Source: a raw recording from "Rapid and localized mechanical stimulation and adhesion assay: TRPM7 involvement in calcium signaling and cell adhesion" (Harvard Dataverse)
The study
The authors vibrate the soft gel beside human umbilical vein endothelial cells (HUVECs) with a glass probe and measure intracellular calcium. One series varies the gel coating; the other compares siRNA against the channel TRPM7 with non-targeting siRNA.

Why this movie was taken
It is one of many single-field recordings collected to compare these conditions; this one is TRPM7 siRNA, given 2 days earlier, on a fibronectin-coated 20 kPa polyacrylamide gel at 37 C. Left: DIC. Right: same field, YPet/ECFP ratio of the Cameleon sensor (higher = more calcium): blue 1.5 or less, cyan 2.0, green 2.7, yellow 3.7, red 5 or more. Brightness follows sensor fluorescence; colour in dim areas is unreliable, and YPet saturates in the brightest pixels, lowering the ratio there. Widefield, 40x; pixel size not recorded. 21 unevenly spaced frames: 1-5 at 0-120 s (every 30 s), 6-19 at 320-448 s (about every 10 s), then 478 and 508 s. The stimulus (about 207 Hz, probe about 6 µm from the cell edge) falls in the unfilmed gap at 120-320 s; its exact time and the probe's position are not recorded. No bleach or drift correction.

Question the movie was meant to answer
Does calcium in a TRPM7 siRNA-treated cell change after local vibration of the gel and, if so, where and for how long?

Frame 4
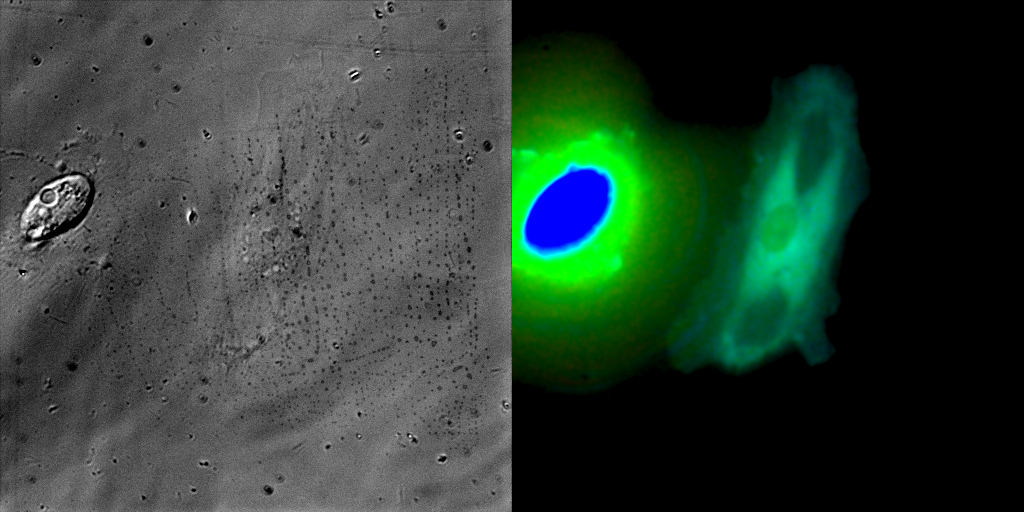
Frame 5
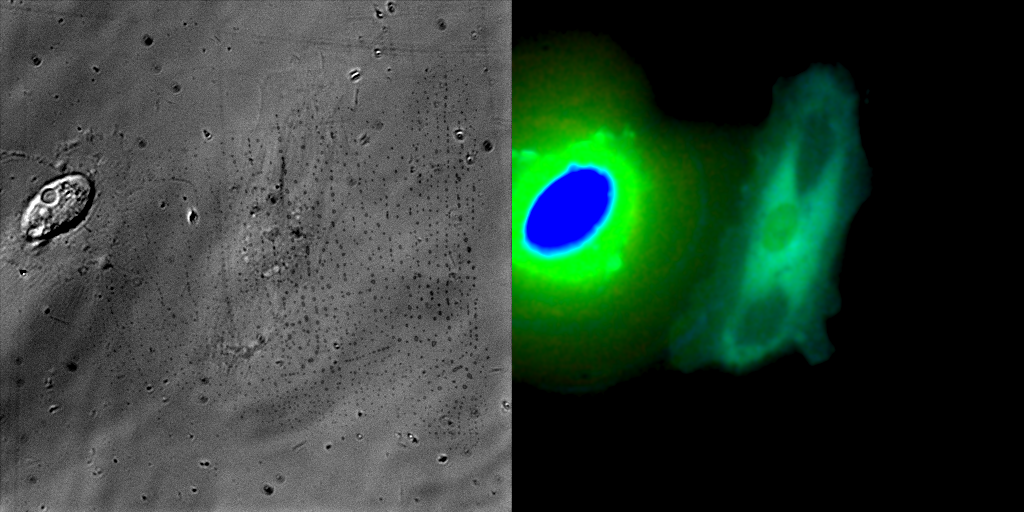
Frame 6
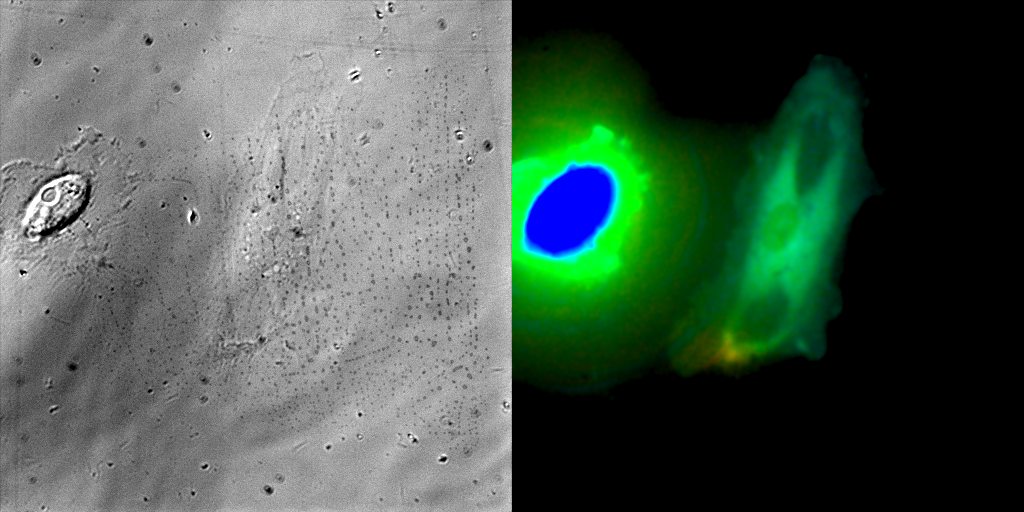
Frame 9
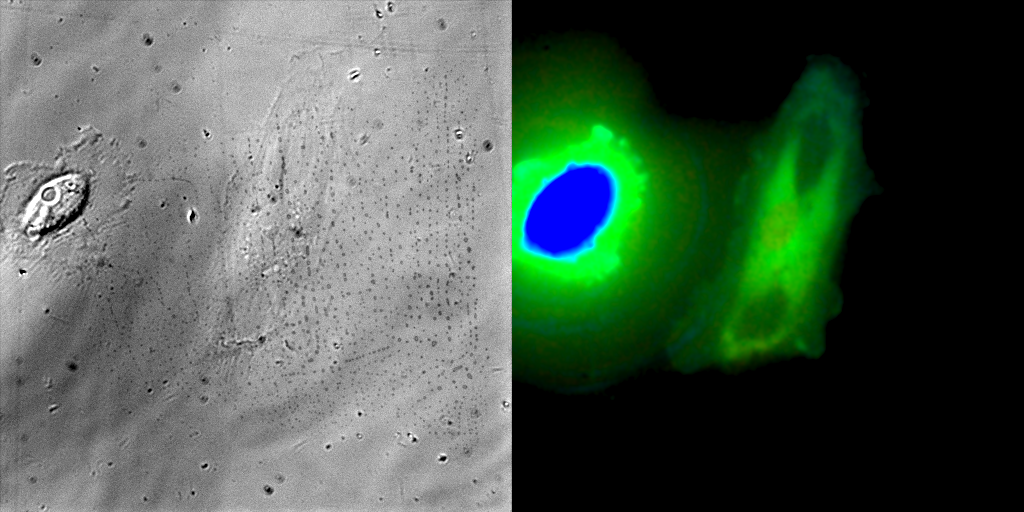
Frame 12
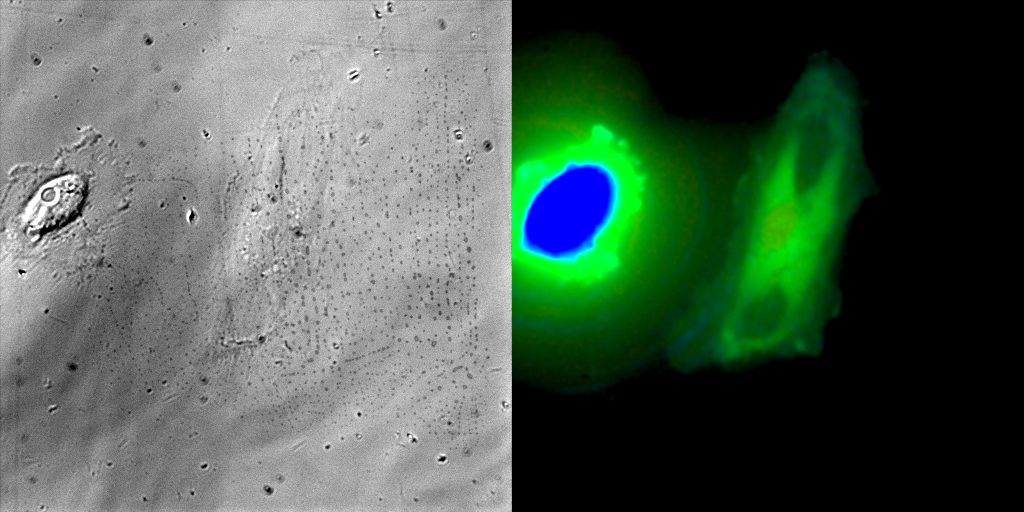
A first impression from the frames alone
Calcium rise starts at one corner, keeps growing there after filming resumes, and weakens as it spreads. Seen: the corner is at about 3.6 in the first post-gap frame while the body is near rest. The corner reaches about 3.8 one frame later, and the body peaks at about 2.75-2.8 another one to two frames later. The far end reaches only about 2.4. Inference: the source is still active after the vibration, if filming resumed directly after it, so the corner is not just relaxing from a passive mechanical influx. Release beyond it is too weak to regenerate the signal. Established: HUVECs can give local responses to this kind of vibration without any knockdown, so linking the attenuation to TRPM7 loss is speculative.

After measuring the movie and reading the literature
Calcium starts at one corner and fades outward
After the gel beside it was shaken (not filmed), one blood-vessel cell had raised calcium at one corner, kept rising there for about one more ten-second frame, and then showed a later, weaker rise along its length, a local kind of response this laboratory had already described.

First, what cannot be tested: the vibration was not filmed, the probe position is unknown, and no drug or calcium-free run exists for this cell. Cause and mechanism are therefore inference.

What is seen is one event in one cell. When filming resumes, calcium is high at only one place, the end corner facing the rounded neighbour. Its sensor ratio is 3.54 in frame 6, 3.75 in frame 7 and falling by frame 8. The extra climb is about 0.2, against pre-gap frame-to-frame changes of at most 0.05, and appears in 24 of 25 small blocks. With distance the peak is later and smaller: frame 7 at the corner, 8 in the lower body, 9 near the nucleus, 10-11 at the far end, where it reaches 2.44. The far third rises 0.42 times as much as the near third, or 0.34-0.44 by other choices. Drift, clipping and the neighbour's glow do not explain it; removing the glow keeps or enlarges the rise. Projection and smoothing are the same in every frame and would not raise and then lower one corner.

Corrections: the body was already about 0.1 up in frame 6, partly baseline creep. The outermost corner barely rises, so the hot zone also widens inward. By frame 11 the body exceeds the corner, which may mean body release or merely faster clearance in a thin corner.

Is the source still active? Diffusion and clearance alone cannot raise the maximum, and the whole-cell excess also grows. A passive model fails; a continuing-source model does better, but has more parameters and misfits both ends. So calcium was still being added just after frame 6. Because filming resumes directly after vibration, this may be only the first seconds of an ordinary response. In the other movies the near-site signal falls in 3 of 3 where it can be tested, two of them partly capped, so this is no general trait.

On TRPM7: far/near is 0.42, 0.12, 0.48 (noisy) and 0.65 in four knockdown cells, 0.96 and 1.21 in two non-targeting cells. Six cells on a capped scale cannot show an effect, and one knockdown cell even fires at its opposite end.

The source paper already says responses are strongest near the probe and weaker farther away. The 2011 paper from this laboratory defined local responses, found them in 20% of untreated cells, and made them the majority by blocking stretch-activated channels, stores or phospholipase C. What is left is a timing detail in one cell. Real, but ordinary.

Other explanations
1. Passive relaxation of a completed influx: about 7%. The maximum and total both grow. Survives only with an unresolved hotter microdomain or slow sensor response.
2. Larger wave finished inside the 200 s gap: about 10%. Body near baseline in F6 and peaking later argues against; the gap is unfilmed.
3. Spontaneous event, probe contact or injury instead of substrate vibration: about 10%, untestable; the lower-right corner changed outline across the gap.
4. Drift, clipping, halo or processing: about 3%. Shift at most 0.1 px in F6-F8, brightness unclipped, neighbour halo flat; subtracting a halo of 0-20 grey levels keeps or enlarges the rise.
5. TRPM7 loss causes the attenuation: cannot tell, about 10%, and not excluded alongside the best explanation. Far/near 0.42, 0.12, 0.48 (noisy), 0.65 in four TRPM7 cells; 0.96, 1.21 in two non-targeting cells; several values capped, no statistics possible. In the 2011 study 20% of untreated HUVECs were local.

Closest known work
Nearest: PMC4422584 (opened), same assay and cells, reports a localized rise weakening with distance. 
PMC3203865 (opened): same laboratory, lateral 140 Hz probe; 80% global, 20% local in untreated HUVECs; local if the far-third rise is under half of the near-third. This cell (0.42) is local by that rule if the corner is the probe side. Gd3+, thapsigargin and U73122 gave mainly local responses; EGTA abolished most. It already proposes influx, then IP3 and store release. Left as new: only the one-cell detail that the corner is still rising at the first post-gap frame, and the late gradient reversal.
PMC4337650 (passages opened): TRPM7 in force-induced ER release, human mesenchymal stem cells, laser tweezers.
PMC4300085 (passages opened): model of abortive and propagating IP3-receptor waves.
PMC3531288 (not opened; abstract only): mechano-stimulated waves along chains of endothelial cells.

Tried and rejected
Drift, clipping and halo as causes. Passive spread from F6, with three ratio-to-calcium transforms. Continued near-site rise as a general trait: 0 of 3 testable; one capped movie shows a slightly larger hot area (13717 to 15201 px), which is not a test of it. TRPM7 specificity: direction only, six cells, capped scale. Fitted transport coefficients (80-120 um2/s) are not used as evidence: pixel size is inferred, the cell boundary against the halo was drawn by hand, and the transform limits were assumed. Could processing have made it? Widefield projection, 1.5 px smoothing, sequential channel exposure and the log colour scale can blur the edge of the hot zone and shift absolute ratios, but they are the same in every frame and would not raise then lower one corner. The outermost, dimmest corner remains the least reliable part.

